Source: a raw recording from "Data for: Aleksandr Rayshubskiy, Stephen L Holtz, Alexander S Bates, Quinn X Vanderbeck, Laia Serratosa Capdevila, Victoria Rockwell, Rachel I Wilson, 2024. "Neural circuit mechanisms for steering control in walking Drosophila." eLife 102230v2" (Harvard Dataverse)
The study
The authors investigate neural circuits that control steering in walking Drosophila. This deposit holds 177 imaging trials of 60.5 s from four experimental and four control flies, apparently to compare pump puffs with and without a P-EN1 driver.

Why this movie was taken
It is one trial of many (experimental fly 19, trial 23), not chosen for what it shows. Two-photon imaging of the central complex in a living fly, inferred to be tethered on a ball. Inferred from labels: GCaMP6f (brighter when calcium rises) in E-PG compass neurons, and the ATP-gated channel P2X2 in P-EN1 neurons. Top: green is channel 1 (inferred GCaMP6f), magenta the red detector (source unknown). Bottom: green dF/F of the same field, black-red-yellow-white for 0 to 2.3; F is each pixel's 20th percentile. Pulses inferred to be puffs (presumably ATP; site and dose unrecorded) at 8.4, 23.9 and 45.4 s. 250 frames, 0.2421 s each; each averages 3 volumes of 16 planes, so depths overlap. Smoothed, no motion correction: brain movement can also change dF/F. Neuropil, orientation and scale are not given; walking is not shown.

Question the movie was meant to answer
Does the compass neuron calcium signal change in level or position over the trial, and is any change related to the puffs?

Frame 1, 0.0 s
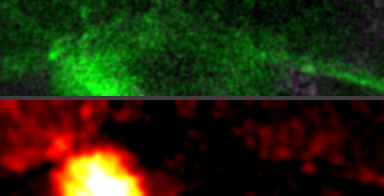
E-PG neurons are the fly's compass. Each links a wedge of the ellipsoid body to a glomerulus of the protocerebral bridge, and in other work recurrent excitation and broad inhibition confine their activity to a "bump" that tracks heading. P-EN neurons close the loop: E-PG activity drives them in the bridge, turning signals bias their left and right populations, and their offset projections back to the ellipsoid body push the bump around the ring. Here P-EN1 cells presumably carry P2X2, so an ATP puff should open cation channels and depolarize them without a turn, testing whether that drive moves or reshapes the compass signal.

Before any puff, the E-PG population already holds a strong, localized calcium signal: GCaMP6f is concentrated in one patch whose dF/F reaches the top of the scale, while most other neuropil stays near baseline. This is what a bump would look like, although the unidentified neuropil and overlapping depths prevent me from assigning it a heading. Because baseline is each pixel's own 20th percentile, this patch must be much dimmer for part of the trial, so activity probably moves or fades. The thin fibre on the opposite side is bright but has low dF/F, so it is near its own baseline.

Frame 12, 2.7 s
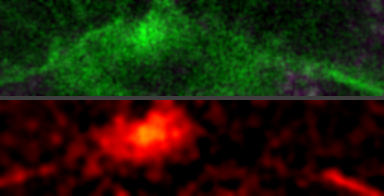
The E-PG activity bump travels along the neuropil before any puff, so the network is moving it without P2X2 drive. For about 1.5 s the active patch mostly shrinks and draws away from its starting edge. It then stretches along the arch at 1.7–2.2 s, with old and new sites active together, and by 2.7 s it sits near the top while the old site is almost at baseline. This handover between neighbours is what a ring attractor would produce: P-EN input probably recruits the next E-PG cells while inhibition silences the previous ones. A turn by the fly is the likely cause, but walking is not shown.

The arch around a dark centre suggests the ellipsoid body, though I cannot confirm that. Peak dF/F falls to mid-scale, yet raw GCaMP6f there is still bright, so a higher local baseline may explain part of the drop. Thin fibres flicker at their edges, consistent with slight brain movement, but they shift far less than the bump.

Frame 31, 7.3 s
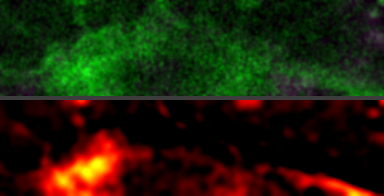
The E-PG population loses its bump and then regains it in a different place, all before the first puff, so P2X2 cannot be the cause. Activity near the top of the arch weakens from 2.7 s, spreads faintly onto the opposite flank at 3.6–4.1 s, draws back to the top and is almost at baseline by 5.8–6.6 s. GCaMP6f usually decays in well under a second, so a fade over about 3 s probably reflects weakening drive rather than slow indicator decay. In warmed flies, bump amplitude rose as walking sped up, but not when P-EN output was blocked (PMC5440168), so slower walking could explain the fade, but activity may also have moved outside the imaged region.

Between 6.6 and 7.3 s, the flank near the original site lights up strongly without a visible sweep from the top. A sudden turn, or recovery of the bump at a new position, is plausible. The brain is briefly displaced at 7.3 s, but similar displacements at 4.9 and 6.3 s came without flank activation, the flank was already brightening at 7.0 s with the brain still, and raw GCaMP6f rises too, so E-PG calcium did rise.

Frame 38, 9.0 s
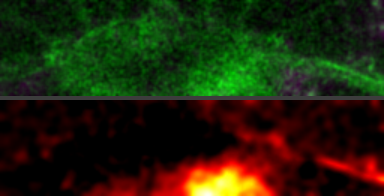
The E-PG population builds its bump on the original flank to the top of the scale by 7.8 s, then gives it up and re-forms it on the opposite flank by 9.0 s. The old bump dims from 8.0 s and by 8.3 s is only a weak band creeping toward the top of the arch. At 8.5 s that band is still faintly active while a separate patch lights up low on the opposite flank, and by 8.7 s the new patch is strong and the rest of the arch silent. E-PG cells between the two sites stay near baseline, so the bump probably jumped there rather than sweeping on over the top.

The loss begins before the puff at 8.4 s, so P2X2 is unlikely to have started it. The rise at the new flank coincides with the puff: depolarized P-EN1 cells could excite those E-PG neurons while inhibition silences the rest, but a sudden turn could look similar. Fine processes beside the new flank brighten too, including a small loop on the fibre, while landmarks in the second detector shift little. They are therefore probably E-PG neurites filling with calcium, some perhaps axons running to the gall (PMC5440168), rather than tissue coming into focus. Repeat puffs are needed to separate cause from coincidence.

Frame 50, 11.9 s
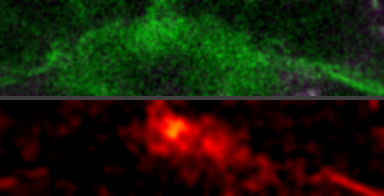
The E-PG bump holds on the new flank for about 1.5 s, then travels back up the arch toward the top. It peaks at 9.5–9.7 s, spreads up the flank at 10.4 s while its base weakens, and collapses to faint activity on the upper flank by 10.9 s. E-PG cells near the top then strengthen through 11.9 s, with a weaker patch beside them on the flank it left.

This orderly handover suggests the ring network is still moving one bump rather than being locked by the puff. The hold could reflect lingering P2X2 drive and the return its decay as ATP clears, but a turn and counter-turn would look the same, and similar travel occurred before any puff. A fly that sensed its compass displaced might also turn back to correct it. The drop by 10.9 s is fast enough for ordinary GCaMP6f decay after drive stops. Peak dF/F at 11.9 s is only mid-scale although baseline GCaMP6f at that site is no higher than on the flanks, so the drive is probably still weak. The brain is briefly displaced at 11.2–11.4 s but has settled by 11.9 s, when raw GCaMP6f is dimmer on the flank and brighter at the top.

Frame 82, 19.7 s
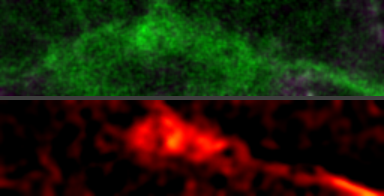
The E-PG network keeps its bump on the upper arch for almost 8 s, with two brief trips onto the upper part of the puff-side flank. Calcium at the top climbs until it saturates the scale at 13.4 s, then falls to a modest level by 15.8 s. The bump leaves the top at 16.3 s, is strong on the upper flank at 16.5–16.8 s and is back toward the top by 17.5 s. A weaker trip follows at 18.0 s, and activity ends as a broad band over the top. Small excursions that return suggest a ring attractor holding a roughly steady heading while the fly makes small turns. The changes in strength may reflect walking speed, but neither is shown.

All this happens 3.5–11 s after the puff, and both trips stop above the low site that lit up then, so the P2X2 drive has left no obvious lasting lock there, although slow ATP clearance is not excluded.

The lateral fibre brightens and dims with the top bump while landmarks in the second detector stay put at 13.4 s, so it probably carries E-PG axonal calcium. The brain is briefly displaced at 16.8, 18.0 and 19.4 s, but the first trip had already begun with the brain still.

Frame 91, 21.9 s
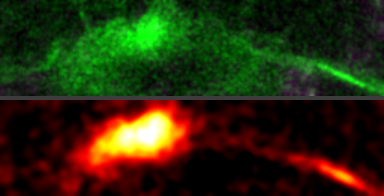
The E-PG network rebuilds a strong bump near the top of the arch, then shifts it toward the original flank, about 2 s before the second puff. Until 20.4 s, dF/F there stays modest. It climbs mostly in place from 20.9 s, strengthening sharply by 21.1 s, and by 21.9 s it saturates the scale as activity spreads down the original flank and withdraws from the other side.

Strength thus rises before position clearly changes, as if recurrent excitation regained drive first and P-EN input then biased the bump sideways. The fly may have resumed walking and turned, but neither is shown. Coming about 13 s after the first puff, this is probably ordinary network dynamics, and it means the second puff will meet a bump that is already strong and moving.

Landmarks in the second detector do not move during the rise, so this is a real calcium increase. The lateral fibre brightens in step with the bump, as expected if the same E-PG cells send axons along it toward the gall (PMC5440168).

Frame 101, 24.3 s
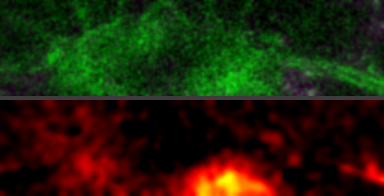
The E-PG network abandons a stable bump and re-forms it across the arch just as the second puff arrives. By 22.4 s the bump has finished sliding onto the upper original flank, where it stays until 23.8 s with only modest weakening. At 24.1 s it is dimming as the first faint activity appears low on the opposite flank, and by 24.3 s that low site is strong, cut off by the edge of the imaged region, while the old one is faint. E-PG cells over the top never light up in between.

This is better evidence for a puff effect than the first puff gave, because here nothing was fading beforehand and the bump again lands on the same low site. P2X2-depolarized P-EN1 cells probably excite a fixed group of E-PG neurons, and broad inhibition then silences the old bump, whose loss in about half a second suits abrupt loss of drive plus GCaMP6f decay. A sudden turn, or a startle to the puff, remains possible.

Brain movement does not explain it: landmarks in the second detector stay still through the switch. The small loop on the lateral fibre lights up again, as it did after the first puff, so the same E-PG processes are probably being recruited.

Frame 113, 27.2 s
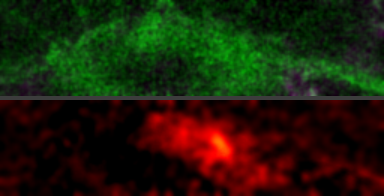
The E-PG network builds the puff-side bump to a strong peak, then releases it and lets it move back up the arch. Activity on the original flank sinks to a trace as GCaMP6f dF/F low on the opposite flank saturates the scale at 25.0–25.3 s, 1.1–1.4 s after the puff. That site weakens through 26.7 s while activity reappears toward the top, and by 27.2 s a moderate band spans the top and upper flank.

The first puff was followed by much the same sequence: a peak at about 1.1 s, fading by 2.5 s and a return to the top by 3.5 s. This repeat strengthens the case for transient P2X2 drive through P-EN1 cells, probably ending as ATP clears or the channels desensitize, after which the ring relocates its bump. The return could also be the fly turning to correct a displaced compass, and a stereotyped turn to the puff could still produce the whole sequence.

Landmarks in the second detector are still until 25.0 s and move only briefly, most at 25.5 s, so movement did not create the rise. The looped process on the fibre brightens with the low bump and fades as it weakens.

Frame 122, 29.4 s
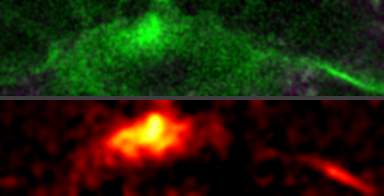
The E-PG network completes the bump's return to the top of the arch, then strengthens it sharply there. At 27.5–27.7 s activity is weak and spread over the top and puff-side flank. It brightens along the top at 27.9 s and withdraws from the flank by 28.2 s, probably as local excitation and broad inhibition favour the top cells. After a dip at 28.7–28.9 s, GCaMP6f dF/F jumps almost to the top of the scale between 29.2 and 29.4 s, with a shoulder toward the original flank.

By 5.5 s after the puff, any P2X2 drive no longer holds the bump on the puff side. The late surge resembles the unprompted one near 21 s, so renewed walking or a turn is likelier than a direct puff effect.

The lateral fibre rises and falls with the bump, but landmarks in the second detector stay put throughout, so this is better read as axonal calcium from the same E-PG cells than as focus. The change in strength, like the relocation, is therefore probably real.

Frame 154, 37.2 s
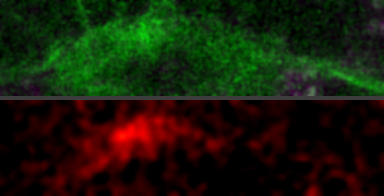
The E-PG network swings its bump back and forth over the upper arch while its strength rises and falls. At 29.6–29.9 s the bump is near or at the top of the scale and slides onto the upper original flank, where it weakens by 30.6 s. From 31.1 to 32.6 s it is a weak band over the top, leaning to the puff side. It then saturates the scale at the top at 33.0–33.3 s, falls back by 34.5 s, and peaks again at 36.0 s before tilting onto the original flank at 36.2 s and fading by 37.2 s. P-EN input during small turns and counter-turns could produce the swings, with walking bouts setting the strength, though neither is shown.

No puff falls here, so these swings, 5.5–13 s after the second, are probably ordinary dynamics; as after the first puff, the bump stays on the upper arch.

The lateral fibre brightens with the bump, again as if it holds E-PG axons. The brain is displaced only briefly, at 29.6 and 33.8 s, and is steady at 29.9, 33.0–33.3 and 36.0 s, so movement does not account for the peaks.

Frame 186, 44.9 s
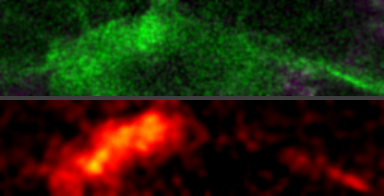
The E-PG network moves its bump onto the puff-side flank and back with no puff, about 16 s after the second one. The bump slips down the original flank by 38.1 s and returns to the top at 38.6–38.9 s. After a weak interval at 39.1–39.6 s, when the brain is also briefly displaced, moderate activity is on the lower opposite flank at 39.8 s, then spans that flank and the top at 40.1–40.3 s. It is back at the top by 41.1 s, strong there at 41.3–42.5 s as it leans to the original side, and faded by 43.7 s. This continuity suggests a sweep over the top both ways, as P-EN input during a turn and counter-turn would drive.

Arrival on that flank is therefore not unique to puffs. But this visit was under half the puff-evoked level and brief, its peak sat higher on the flank, and the looped process on the fibre did not light up, so it does not mimic the puff response closely.

After a brief lean toward the puff side at 44.2 s, E-PG activity at 44.9 s is strong and unusually elongated from the top down the original flank, perhaps a bump in transit. The third puff, 0.5 s away, should therefore meet activity on the side opposite its expected target, a useful test.

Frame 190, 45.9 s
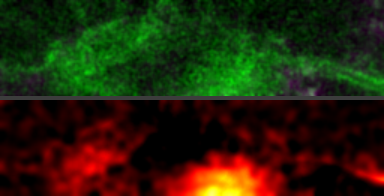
The E-PG network drops a settled bump and re-forms it on the puff-side flank within about half a second of the third puff. The elongated activity was indeed in transit: it leaves the top and concentrates on the original flank by 45.2–45.4 s, then holds there at 45.7 s while only faint dF/F appears low on the opposite side. By 45.9 s that side nears the top of the scale, the old site is weak and the top is silent.

With no visible sweep over the top, this looks like a jump, though passage through the cropped lower ring or between frames is possible. Three puffs have now been followed by the same low destination, whether the bump on the original side was fading, strong and high, or strong and low, which favours P2X2-driven P-EN1 cells exciting a fixed E-PG group while broad inhibition silences the rest. A startle turn remains possible.

Landmarks in the second detector do not move across the switch, so brain movement did not make it abrupt. The fibre's change of form is better explained by different E-PG processes filling with calcium: the strand that followed the old bump dims as its neighbours brighten.

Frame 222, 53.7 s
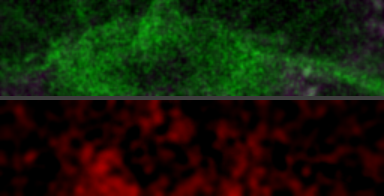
The E-PG network strengthens its puff-side bump, shares activity between the two lower flanks, and then nearly loses it. GCaMP6f dF/F saturates low on the puff-side flank from 46.2 to 47.1 s, 0.8–1.7 s after the third puff, and the looped process on the fibre lights up for the third time. By 47.9–48.6 s both lower flanks are active, the original one briefly the stronger at 48.4 s, but at 49.6–49.8 s the puff side is strong and alone again. Weak activity then favours the original flank (51.0 s), the puff side (52.5 s) and almost nowhere (53.7 s), while the top stays near baseline.

A bump swaying across the cropped lower ring could light both flanks this way, though two competing peaks are possible. The fade could mean the bump lies out of view or drive has dropped, perhaps as the fly stops walking.

The return to the top within 3.5 s, which I treated as part of the puff response, did not recur. What repeats is the prompt, strong rise at one low site together with the looped process. The brain is displaced only briefly, at 50.5 s, so movement does not explain the alternation or the decline.

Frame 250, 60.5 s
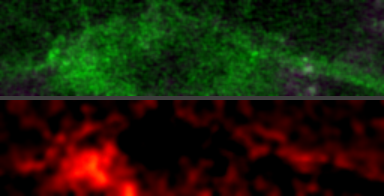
The E-PG network regains a moderate bump and moves it between flanks twice with no puff, so P2X2 has not frozen the ring. GCaMP6f dF/F reaches about half scale on the original flank at 54.9 s and spreads up to the top at 55.9–56.1 s. It is very weak everywhere at 56.4 s, then about half scale on the puff-side flank at 56.6–57.1 s, which suggests a sweep over the top. It extends back toward the top by 58.3 s. At 59.3 s both lower flanks are weakly active and the top is silent, before the original flank strengthens again by 60.0–60.5 s. That second crossing, like the sharing at 48.6 s, fits passage through the cropped lower ring, probably driven by P-EN input during turns.

The visit at 57 s, 11 s after the last puff, shows again that the puff-side flank is used without puffs. But it was only about half as strong as the puff responses, peaked higher on the flank and did not light the looped process, so a strong response at the low site remains tied to the puffs.

Calcium thus changes in level and position throughout. The abrupt, repeated rise at one low site after all three puffs points to P-EN1 drive, but without walking data this movie alone cannot exclude a reaction to the puff.

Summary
E-PG compass neurons hold a local bump of activity through recurrent excitation and broad inhibition, while P-EN input is known from other work to shift it during turns (PMC5440168). Here the E-PG calcium signal behaves mostly like one bump moving around an arch, probably part of the ellipsoid body. It starts on one flank (0.0 s), travels to the top (2.7 s), fades, and reappears on the original flank by 7.3 s. At the 8.4 s puff it re-forms low on the opposite flank (8.7–9.0 s), returning to the top by 11.9 s. It stays on the upper arch, with brief trips to the upper puff side at 16.5–18.0 s, until about 22 s, when it slides to the original flank. After the 23.9 s puff it re-forms opposite (24.3 s) and is back near the top by 27.9 s, where it swings to both sides and varies in strength until about 37 s. It visits the puff-side flank without a puff at 39.8 s. After the 45.4 s puff it switches there by 45.9 s, then alternates between flanks, ending moderately active on the original one.

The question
E-PG calcium clearly changes in level and position, including before any puff (0.0–7.3 s). A puff effect is well supported. A low site on one flank rose within about 0.6 s of all three puffs and reached about 2.2 dF/F each time. More than 10 s from a puff it never exceeded about 0.65. A small looped process on the lateral fibre also lit up after each puff and at no other time. The second and third puffs displaced a settled bump; before the first it was already fading. Unprompted visits at 39.8 and 57 s show that the flank itself is not puff-specific, but they were weaker and peaked higher up. Other positions reached the top of the scale without puffs. Landmarks in the second detector stay still at each switch, so brain movement does not explain the jumps.

Other trials of this deposit agree. In two more flies with the P-EN1 driver, all seven puffs raised one fixed site by 1.2–2.2 dF/F, from different starting positions, against at most 0.5 unprompted. In one driver-free fly, rises after six puffs were no larger than its unprompted ones; a second control fly showed no clear bump and tells us little. P2X2-driven P-EN1 cells are therefore the likeliest cause. The inferred labels, the unrecorded substance and the missing walking data keep this short of proof.

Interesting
Bump strength and position seem partly separable. Activity near the top grew before shifting at 20.9–21.9 s and rose and fell repeatedly at 29.4–37.2 s, with the brain steady at most peaks. Separate inputs might set gain and heading, with walking speed a candidate for gain. Confidence is moderate for the pattern and low for the cause; ball tracking would test this.

The bump relocates in two ways: a handover between neighbours (1.5–2.7 and 40–41 s) and an apparent jump at all three puffs, with E-PG cells over the top staying silent. Strong local drive might win by inhibition rather than pushing the bump along. Confidence is moderate that the patterns differ, low on mechanism, because the lower ring is cropped. Faster imaging of the whole ring with varied puff sites would test it.

The lateral fibres seem to carry a second readout. One strand follows the bump at the top on both sides of the arch, and neighbouring strands follow the puff-side flank, so they are probably E-PG axons, perhaps bound for the gall (PMC5440168), sorted by ring position. Confidence is moderate; tracing single E-PG cells would settle it.

Recovery after puffs varies. The bump returned to the top by about 3.5–4 s after two puffs, but alternated between lower flanks after the third. Network state, residual drive or a corrective turn might matter. The difference is clear, its cause uncertain; repeated puffs at matched bump positions, with P-EN1 calcium and walking recorded, would help.

